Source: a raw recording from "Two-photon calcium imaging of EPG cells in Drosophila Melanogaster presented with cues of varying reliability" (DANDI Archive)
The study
The authors image EPG neurons, the head-direction (compass) cells of the Drosophila central complex, in head-fixed flies walking on an air-supported ball, with a visual stripe and/or wind as direction cues. They ask how cue reliability shapes the head-direction signal and how cues are combined and learned.

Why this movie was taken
It is one of several open-loop recordings; a bright stripe rotates around the fly regardless of its turns. Stripe speed, direction and position are not in the file. Adult female, fly 65, 60D05/GCaMP7f; GCaMP7f brightens with calcium, a proxy for activity. The protocerebral bridge runs across the frame; each half maps the full circle of directions. Top: fluorescence, mean of 12 planes, so depth is lost. Bottom: rise above each pixel's 20th percentile in this clip, more smoothed; leftover brain movement also shows there. In-plane motion was corrected; bleaching was not. Two volumes are averaged per frame, about 0.22 s apart, 0 to 29.88 s. The view may be rotated or mirrored; scale not recorded. Ball heading (cumulative degrees): 0 at 0 s, 144 at 7 s, nearly constant to 11 s, 200 at 14 s, 115 at 15 s, 358 at 21 s, 466 at 27 s.

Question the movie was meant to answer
What does EPG activity in the bridge do, if anything, while a stripe rotates independently of the fly's turns?

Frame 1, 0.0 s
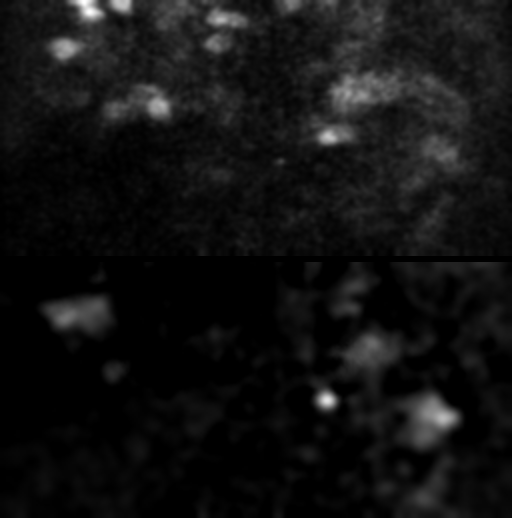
The EPG neurons are the fly's compass cells. From other work, each takes input in one wedge of the ellipsoid body and sends an axon to one glomerulus of the protocerebral bridge (PMC5440168). Recurrent excitation and broad inhibition hold a single bump of activity on the ring, which appears in the bridge as two matched bumps, one per half (PMC9477501). Self-motion signals shift the bump as the fly turns, while visual ring neurons, through plastic inhibitory synapses, tie it to landmarks (PMC12724720). Here the stripe moves regardless of the fly's turns, so the two inputs can disagree; the movie asks whether the bump follows the stripe, the turns, or neither.

At the start, EPG calcium is already uneven along the bridge. One half forms a clear arch of neuropil, with a modest rise in its inner part that could be the bump. A stronger patch beside the descending outer end lies largely inside the arch's curve and not along it, and a compact body beneath the inner end is bright while most other bodies sit low. That combination suggests the brain is at a slightly different depth, so I would not read either as activity. The other half is faint and shows no clear matching bump. The compact, rounded bright bodies are probably EPG somata. One frame cannot show which cue sets this pattern.

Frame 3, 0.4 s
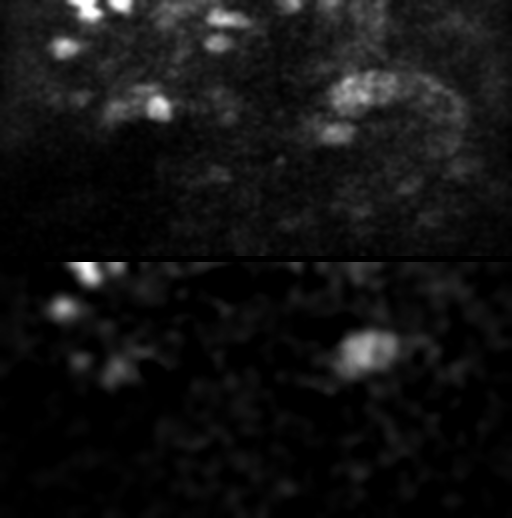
The EPG population now shows one compact zone of raised calcium in the inner part of the clear arch. GCaMP7f there was already modestly up at the start and roughly doubles over two frames, as expected if EPG neurons of a few neighbouring glomeruli stay active together through recurrent excitation while broad inhibition quiets the rest.

The patch beside the arch's outer end is gone by 0.2 s, and so is the rise in the soma beneath the inner end, while several other compact bodies brighten in the same step. GCaMP7f takes about 0.28 s to fall by half in fly neurons (PMC10060165), so a loss this complete in one frame is more likely brain movement, perhaps in depth, than a bump jumping inward.

In the faint half, a weak rise beside the bright compact body may be the partner bump, but probable somata nearby are raised too, so it stays uncertain. The fly turns 35° over the first second, but too little time has passed to separate stripe from self-motion.

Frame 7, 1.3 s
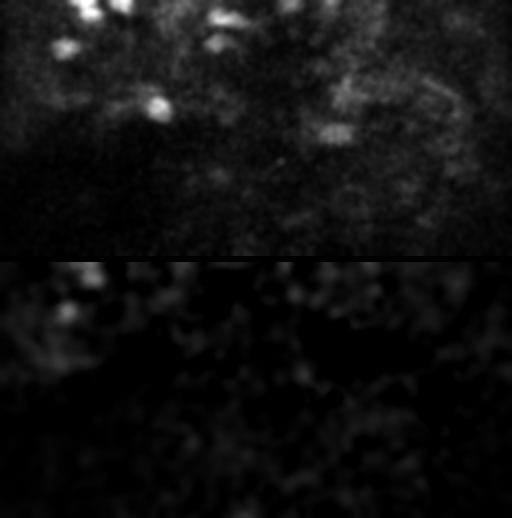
The EPG bump in the inner arch has collapsed. GCaMP7f there weakens by 0.7 s and is gone by 0.9 s, and at 1.3 s that neuropil sits at or near its low level for the clip. A fall this quick, against an indicator half-decay of about 0.28 s in fly neurons (PMC10060165), suggests that those neurons nearly stopped firing. A few probable somata dim along with the bump, as the cell bodies of the same neurons might, while others hold steady, so the imaging has not simply dimmed.

The weak patch beside the bright body in the faint half fades over the same interval, which strengthens the case that it was the partner bump. No equally strong bump replaces them on the arch; only a faint, diffuse rise remains farther out in the faint half. Either the bump weakened overall, perhaps through reduced drive or conflicting cues, or it moved to glomeruli that this view captures poorly. Heading gains 35° over the first second, so the fly was turning as the bump was lost, but without stripe position the cause stays open.

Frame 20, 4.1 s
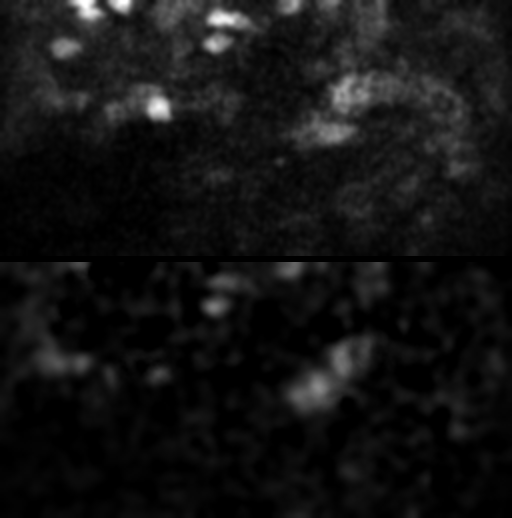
The EPG population has rebuilt a localized bump, now in the innermost glomeruli of the clear half. GCaMP7f rises there by 1.7 s, beside rather than within the probable soma under the arch, and stays high through 4.1 s. From 3.7 s the adjoining inner arch joins it while the innermost part remains bright. The bump has therefore widened outward, perhaps as the start of a shift.

The faint half keeps a weaker rise at its outer end throughout. From other work, the bridge's two maps repeat in the same order, so an inner bump on one side pairs with an outer one on the other; this patch may be the partner. It was already present at 1.3 s, so the earlier collapse was perhaps partly a move toward these glomeruli, with a real dip in amplitude.

The fly gains 39° between 1 and 3 s, as the bump re-forms farther inward, but only 7° between 3 and 4 s, as it starts to widen outward. That would suit self-motion pushing the bump inward, but one step is little evidence, and without stripe position I can't assign the driver.

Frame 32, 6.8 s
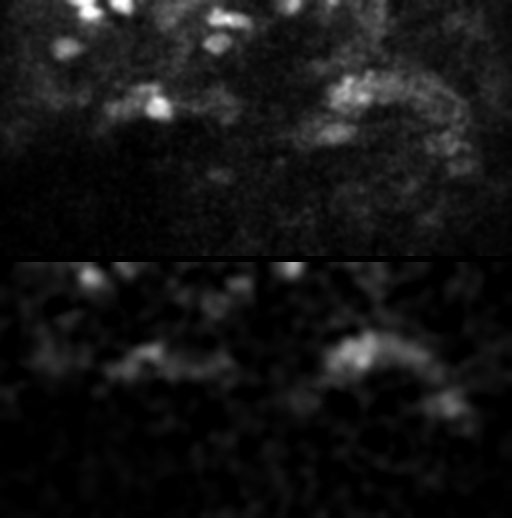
The EPG bump has completed the outward shift that its widening at 4.1 s suggested. GCaMP7f in the inner arch overtakes the innermost glomeruli by about 5 s, and the innermost signal then fades, nearly gone by 6.8 s. This gradual handover through a two-part bump fits a ring attractor, where rotational input recruits neighbours on one side while inhibition and indicator decay clear the trailing side.

In the faint half, the outer patch weakens as neuropil around the bright body rises, farther inward. One bump moving outward while the other moves inward is what the bridge's repeated maps predict for a single rotation, which strengthens the partner reading.

By 6.8 s a weaker rise spreads along the arch to its outer end. The neuropil around the bright body rises with it, so this is probably calcium in a broadening bump.

The fly turns back by 22° between 4 and 5 s, as the inner arch takes over, then gains 85° by 7 s while the bump keeps creeping outward. One direction of turning cannot explain both stretches, so the stripe or internal drift probably contributes.

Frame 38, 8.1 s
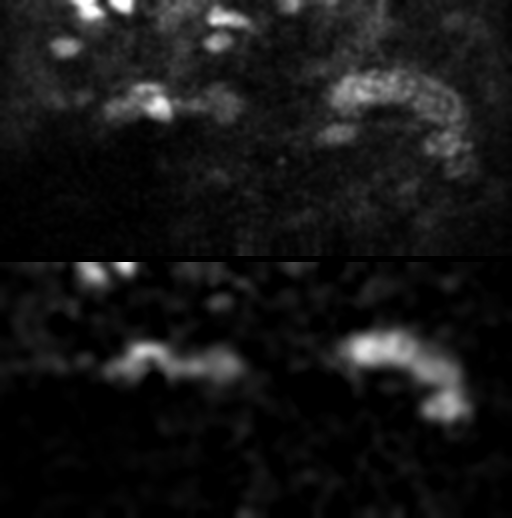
The EPG population is now more active over a wider set of glomeruli. GCaMP7f in the inner arch strengthens by 7.2 s, then its peak edges outward toward the crown as the innermost margin fades, while the outer arch keeps rising to its descending end.

In the faint half, the neuropil around the bright body strengthens, and by 7.9 to 8.1 s the innermost patch joins it. Activity at the outer end of one half and the inner end of the other is what the repeated maps predict, so the outer-end rise is probably calcium.

Heading is nearly constant from 7 s, so ongoing turning is a poor explanation for the later recruitment. The moving stripe may be pulling the bump onward, with old and new positions active together. A general rise in excitation or weaker inhibition could also broaden it, and stripe position would be needed to decide.

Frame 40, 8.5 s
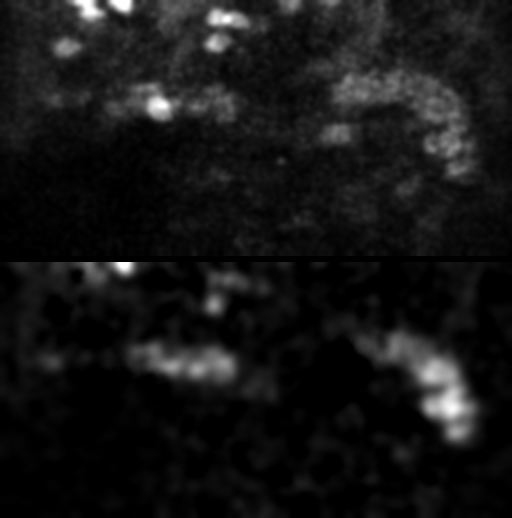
The EPG bump is finishing its move to the outer glomeruli of the clear half. GCaMP7f in the inner arch weakens by 8.3 s and is nearly back to its low level by 8.5 s, while the outer bend and descending end strengthen down to the tip. In the faint half, the rise around the bright body weakens as the innermost neuropil becomes relatively stronger, so both halves shift as one rotation would predict.

The broad activity at 8.1 s now looks like a handover, with old and new positions briefly active together, and a lasting rise in excitation is less likely. Probably the newly driven neurons recruit inhibition that silences the trailing ones. The inner arch loses most of its signal in 0.4 s, quick for an indicator that halves in about 0.28 s in fly neurons (PMC10060165), so those neurons probably stopped firing almost at once.

With heading nearly constant, the moving stripe is the likelier driver, although a brief turn between heading samples or internal drift remains possible.

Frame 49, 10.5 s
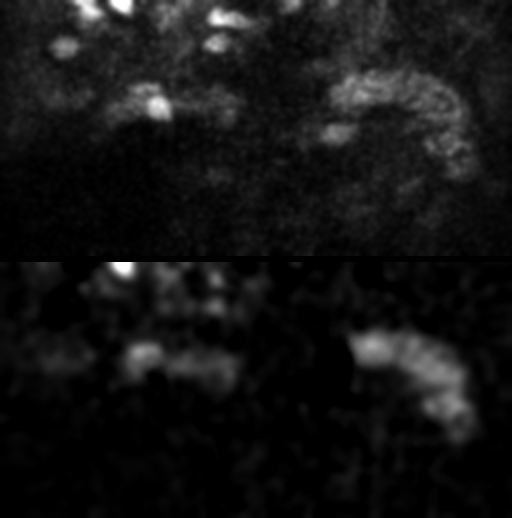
The EPG bump holds at the outer glomeruli of the clear half for about a second and a half, then weakens and flattens. GCaMP7f at the outer bend and descending end stays high to about 10.0 s, with only a gradual loss nearest the tip, and drops by 10.3 s. In the faint half, the innermost neuropil peaks near 9.2 s and fades in parallel, as expected if the two are partners.

By 10.5 s the inner end of the arch has risen almost to the level of the outer arch, and neuropil above the bright body outlasts the inner patch. Both halves are therefore shifting the other way together, which looks like the start of a backward shift in a weaker, broader bump.

Heading stays within about 1°, so turning explains little. The pause and possible reversal do not match a bump that simply follows a steadily moving stripe, which weakens my preference for the stripe as driver; conflict between a moving stripe and a still fly might weaken the bump.

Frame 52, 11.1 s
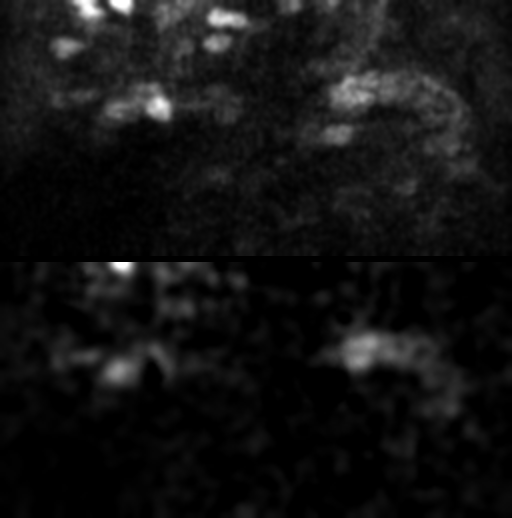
The EPG bump is leaving the outer glomeruli of the clear half and concentrating in the inner arch. GCaMP7f in the outer bend and descending end drops mainly after 10.5 s, and by 10.9 to 11.1 s the inner end of the arch is the strongest, with a weaker tail toward the crown. In the faint half, the innermost patch nearly vanishes while neuropil on the outer side of the bright body strengthens. Complementary shifts in the two halves favour a real bump movement.

Because each half maps a full circle, a bump moving on past the outer end should reappear at the innermost glomeruli. These stay at their low level throughout, and the peak passes through the crown at 10.7 s, so this is a reversal and not continued rotation around the ring.

Heading does not change between 10 and 11 s by more than about 1°, so the bump travels back along the arch while the fly is still. Turning is a poor explanation. The stripe or internal drift could be responsible, though a stripe turning steadily in one direction would not by itself reverse the bump.

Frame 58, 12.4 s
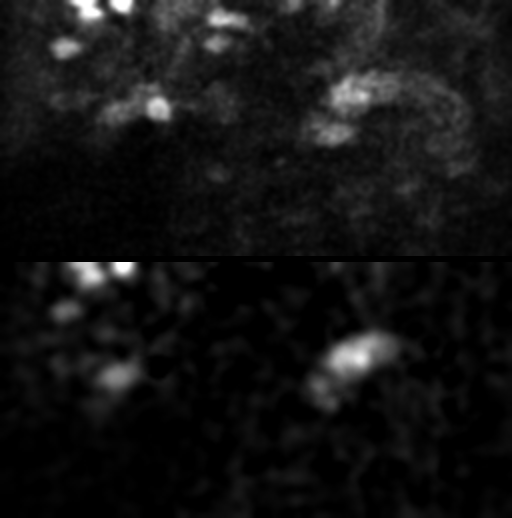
The EPG bump gathers into a narrower, stronger peak in the inner arch and begins to spread toward the innermost glomeruli. GCaMP7f in the outer tail is nearly gone by 11.8 s as the inner arch climbs to a peak near 12.0 to 12.2 s. This fits recurrent excitation strengthening one group of neighbours while broad inhibition silences the rest. Several probable somata brighten along with it, as the cell bodies of the newly active EPG neurons should.

By 12.4 s the innermost neuropil joins in, partly overlapping the probable soma there. In the faint half, the rise narrows to the outer side of the bright body. Inward on one side and outward on the other continues the reversal already under way.

The fly gains only 14° between 11 and 12 s and turns faster after that. The bump was already moving inward before this gain began, so turning cannot have started the return, but it may be helping the last inward step. The outward shift from 5 to 7 s also came with a heading gain, so turning alone remains a weak explanation; stripe input or drift remains possible.

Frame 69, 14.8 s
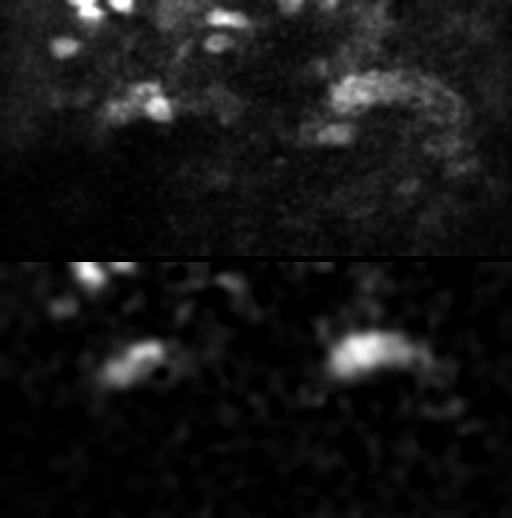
The EPG bump holds in the inner arch until about 14.0 s, with only a weak innermost shoulder. By 14.8 s it has broadened outward toward the crown and the innermost rise is nearly gone. The faint half does the complement, as its GCaMP7f rise strengthens and extends inward around the bright body, so both halves fit one rotation opposite to the shift at 12.4 s.

From 14.2 to 14.6 s the inner arch and faint half dim while the innermost patch brightens. Probable somata change little, so this may be a brief inward excursion at the end of the heading gain, though a small movement of the brain at the turn cannot be excluded.

The fly turns back by 85° between 14 and 15 s, after gaining 56° from 11 to 14 s. The bump's direction changes with the turn, which fits self-motion input. The further outward drift from 5 to 7 s, during a heading gain, still argues against turning alone; stripe input probably contributes, but its position is unknown.

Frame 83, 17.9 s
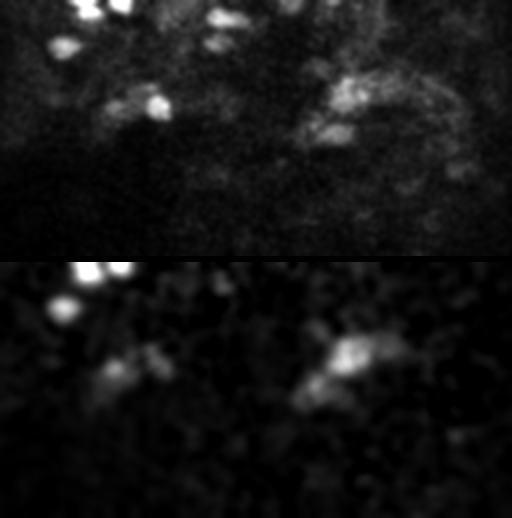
The EPG bump holds from the inner arch toward the crown, strongest near 15.3 to 15.9 s, then shifts inward again. A faint innermost rise at 15.3 s does not last, but from 16.8 s GCaMP7f builds in the innermost glomeruli while the crown side fades, leaving a weaker two-part bump by 17.9 s. In the faint half, the rise retreats from around the bright body to its outer side and dims, the complement expected of one rotation.

The fly stands still between 15 and 16 s, while the bump holds, then turns steadily at about 65° per second from 16 to 18 s, as it moves inward. The bump also moved inward during the gain from 11 to 14 s and outward during the turn back. That repeated match in timing and direction strengthens the case for self-motion input, although the outward drift from 5 to 7 s still doesn't fit and the stripe could be moving the bump too.

The lower amplitude at the end may reflect a bump in transition or conflicting cues. Several probable somata brighten while this part of the ring is active, as expected if they belong to EPG neurons tuned to these headings.

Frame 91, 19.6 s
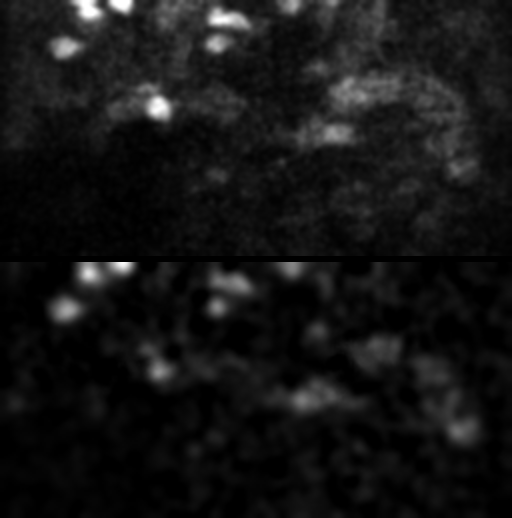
The EPG bump loses its single peak and becomes weak and divided. GCaMP7f in the inner arch falls from 17.9 s and leaves only a low rise toward the crown, while the innermost glomeruli peak near 18.3 s and then dim less. The outer arch rises faintly from 18.5 to 19.0 s and is clear down to its tip by 19.6 s.

Because each half maps a full circle, activity at both ends of the clear half could be one inward-moving bump wrapping around, as the fly's continuing turn of about 45 to 50° per second would predict from the earlier match. The faint half supports this only partly: its outer patch fades and a very weak band appears inward of the bright body, but neuropil around that body rises first, peaking near 18.8 to 19.0 s. That order fits outward movement through the crown instead.

Self-motion and the stripe may be pulling the bump differently, weakening it. Probable somata that were bright with the inner-arch bump dim while others brighten, which suggests that activity is passing between EPG neurons with different preferred headings.

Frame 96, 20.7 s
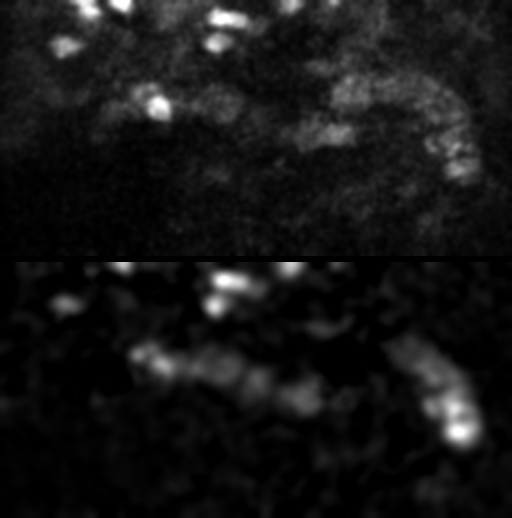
The EPG population has re-formed a strong bump at the outer end of the clear half. GCaMP7f is highest at the descending tip for most of this stretch, and by 20.5 to 20.7 s the rise extends back along the outer bend toward the crown. The low crown-side remnant is gone by 19.8 s, and the innermost glomeruli peak near 20.1 s, then weaken. Probably recurrent excitation is amplifying the new site while broad inhibition clears the old one.

In the faint half, the band inward of the bright body strengthens and by 20.7 s is continuous with the rise around it, the expected partner. Tip first, then spread toward the crown, as the innermost signal fades, favours the wraparound raised at 19.6 s: one bump moving inward during the heading gain, as self-motion input would predict. The earlier rise around the bright body still fits this poorly, and the stripe may contribute.

Both halves dip together at 20.3 s and recover, by amounts that a brief fall in firing could produce. The fly's turning slows over this interval, to about 20° between 20 and 21 s.

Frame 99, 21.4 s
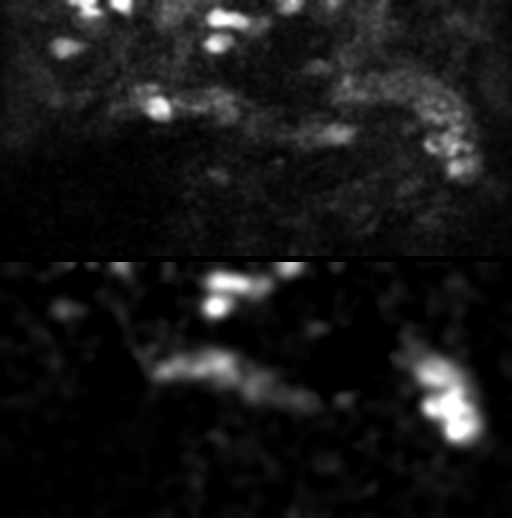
The EPG bump is now strengthening and sharpening at the outer end of the clear half, with little net travel. GCaMP7f rises steadily from 20.7 to 21.4 s, with the outer bend and the glomeruli just above the tip catching up with the tip and the latter passing it, while the weak crown-side edge does not advance. The innermost glomeruli lose most of their remaining signal by 20.9 s, so the two-ended pattern resolves into one dominant site. This is what recurrent excitation and broad inhibition should produce once one group of neighbours wins.

In the faint half, the rise just inward of the bright body strengthens while its outer margin fades, a narrowing that suits a partner bump. A probable soma that brightened as this site became active is still gaining, as a member of the same group should.

The gain of activity toward the bend weakly supports inward movement, but the stalled crown edge gives no clear continued rotation. The fly stops turning at about this time, with heading nearly level from 21 s, so a bump that settles and strengthens here fits self-motion input; the stripe's part remains unknown.

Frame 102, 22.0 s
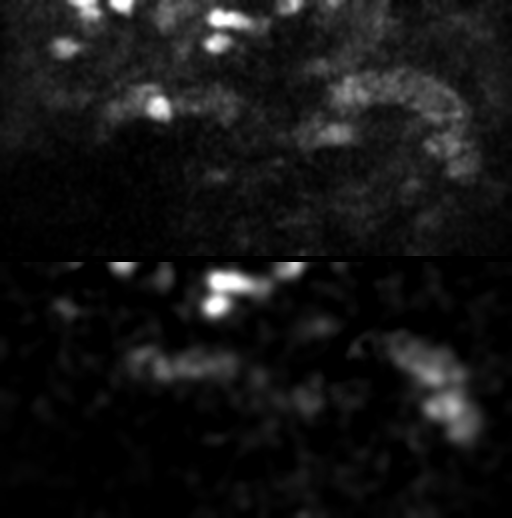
The EPG bump loses amplitude and starts to move off the outer end of the clear half toward the crown. GCaMP7f falls first and most at the descending tip, then in the glomeruli above it, while a weak leading edge advances along the crown from 21.6 s and reaches farther inward by 22.0 s. In the faint half, the rise inward of the bright body fades as a weak one appears on its outer side, the complement expected of a single rotation.

This restarts the inward movement that looked stalled at 21.4 s, so that pause was brief. Heading falls by 7° between 21 and 22 s, so the fly is nearly still and turning, if anything, the other way. Self-motion therefore does not account for this step, as it did not for the shifts between 7 and 11 s; the stripe or internal drift is likelier.

The fall over about 0.6 s fits reduced firing and indicator decay, and bright probable somata nearby hold steady, so general dimming is unlikely. The leading side gains little, so drive probably dropped during the shift.

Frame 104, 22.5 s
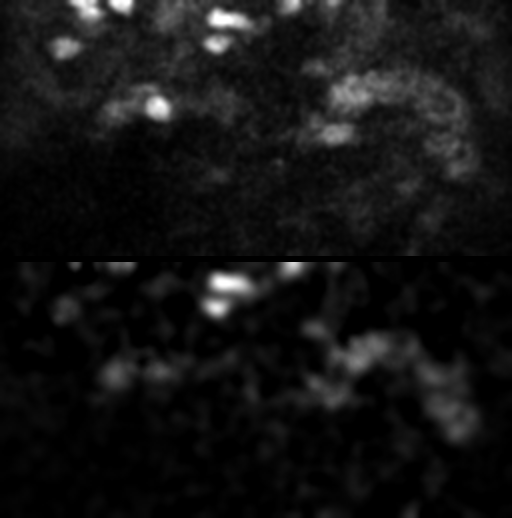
The EPG population hands its activity from the outer glomeruli of the clear half to the inner arch. GCaMP7f in the inner arch rises clearly by 22.2 s and is the strongest part by 22.5 s, when the innermost glomeruli are weakly active too, while the outer bend and tip keep fading. In the faint half, the rise inward of the bright body nearly disappears as a patch grows on its outer side, so both halves fit the same rotation.

The crown never becomes the peak, and for a moment near 22.3 s the old and new sites are about equally active, so this looks more like a jump between overlapping sites than smooth travel. Probably new input excites the inner site as broad inhibition suppresses the old one.

The shift covers roughly 150° of the map, yet heading changes by only about 2° between 22 and 23 s. A matching turn would have to begin and end between the heading samples, so self-motion is a poor explanation. The stripe may be favouring the new site, or the weakened bump may have drifted to it.

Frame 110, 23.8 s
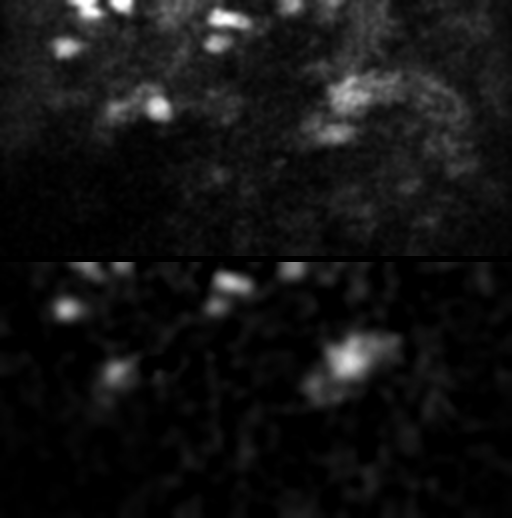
The EPG population completes its switch to one compact bump in the inner arch, which then creeps inward. GCaMP7f there strengthens sharply by 22.7 s, while the outer bend and tip fade and are almost gone by 23.1 to 23.3 s. As at earlier consolidations, one group of neighbours probably wins through recurrent excitation while inhibition silences its competitor.

From 23.1 s the innermost glomeruli rise gradually, and by 23.8 s the peak sits at the arch's inner end with a weaker trailing shoulder toward the crown. In the faint half, the rise around the bright body retreats to a brighter patch on its outer side, the expected complement. The weak innermost signal at 22.5 s had vanished by 22.9 s, so it was not yet the bump arriving there.

Heading is flat to 23 s and gains only about 10° in the next second. The direction of the late creep suits that small gain, so self-motion could contribute to it, but the switch itself happened with the fly nearly still. Probable somata that brightened with the outer bump dim as others brighten, in step with the change in which EPG neurons are active.

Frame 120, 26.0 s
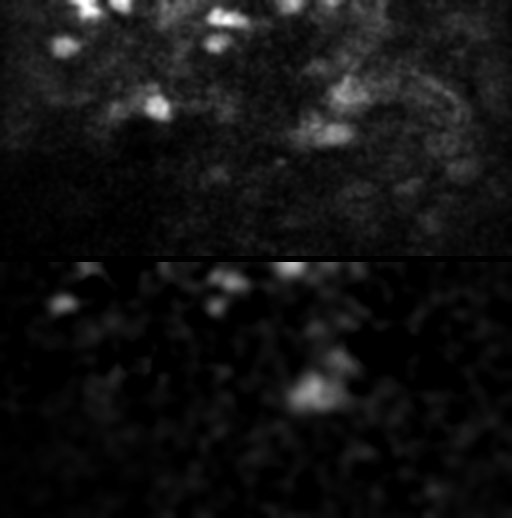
The EPG bump completes its inward step into the innermost glomeruli of the clear half, at lower amplitude. GCaMP7f stays strong in the inner arch until about 24.4 s, the crown-side shoulder is lost by 24.7 s, and the innermost rise matches the shrinking inner arch near 25 s, then dominates by 25.5 to 26.0 s. The trailing side therefore clears faster than the leading side gains, probably because inhibition and reduced drive act before recurrent excitation rebuilds the new site.

This gradual handover comes as the fly starts turning again, gaining 25° from 24 to 25 s and 49° from 25 to 26 s, and it moves the way earlier heading gains did. That supports self-motion input, though the stripe remains possible. In the faint half, the outer patch fades and is essentially gone by 25.3 s with no clear replacement farther out. The partner may have weakened, or reached glomeruli this view captures poorly. The innermost rise partly overlaps a probable soma, so its neuropil amplitude is uncertain. The outer tip shows no clear wraparound yet.

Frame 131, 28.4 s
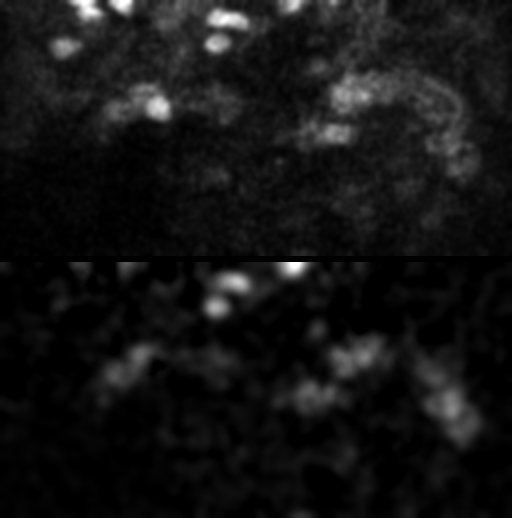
The EPG bump appears to wrap around, then splits into competing sites. GCaMP7f stays high in the innermost glomeruli to 27.0 s while the descending tip lights up by 26.8 s and the rise spreads back along the outer bend. This tip-first order matches that near 20 s and supplies the wraparound missing at 26.0 s, as expected if rotation continues inward on a map whose ends represent neighbouring headings. The fly gains 29° between 26 and 27 s, the direction that goes with inward movement earlier.

From 27.5 s, however, the inner arch also rises as the innermost signal fades. By 28.4 s it rivals the outer bend, where the peak has moved just above the tip, and the crown between them stays low. The faint half regains a rise on the outer side of the bright body, the expected partner of the inner arch, but only a weak band inward of it for the outer bend.

Visual and self-motion input may be supporting different headings before inhibition selects one, as perhaps at 22.5 s. The matching rise in the faint half makes a local change of depth a less likely source of the second site. No heading sample follows 27 s, so the driver remains open.

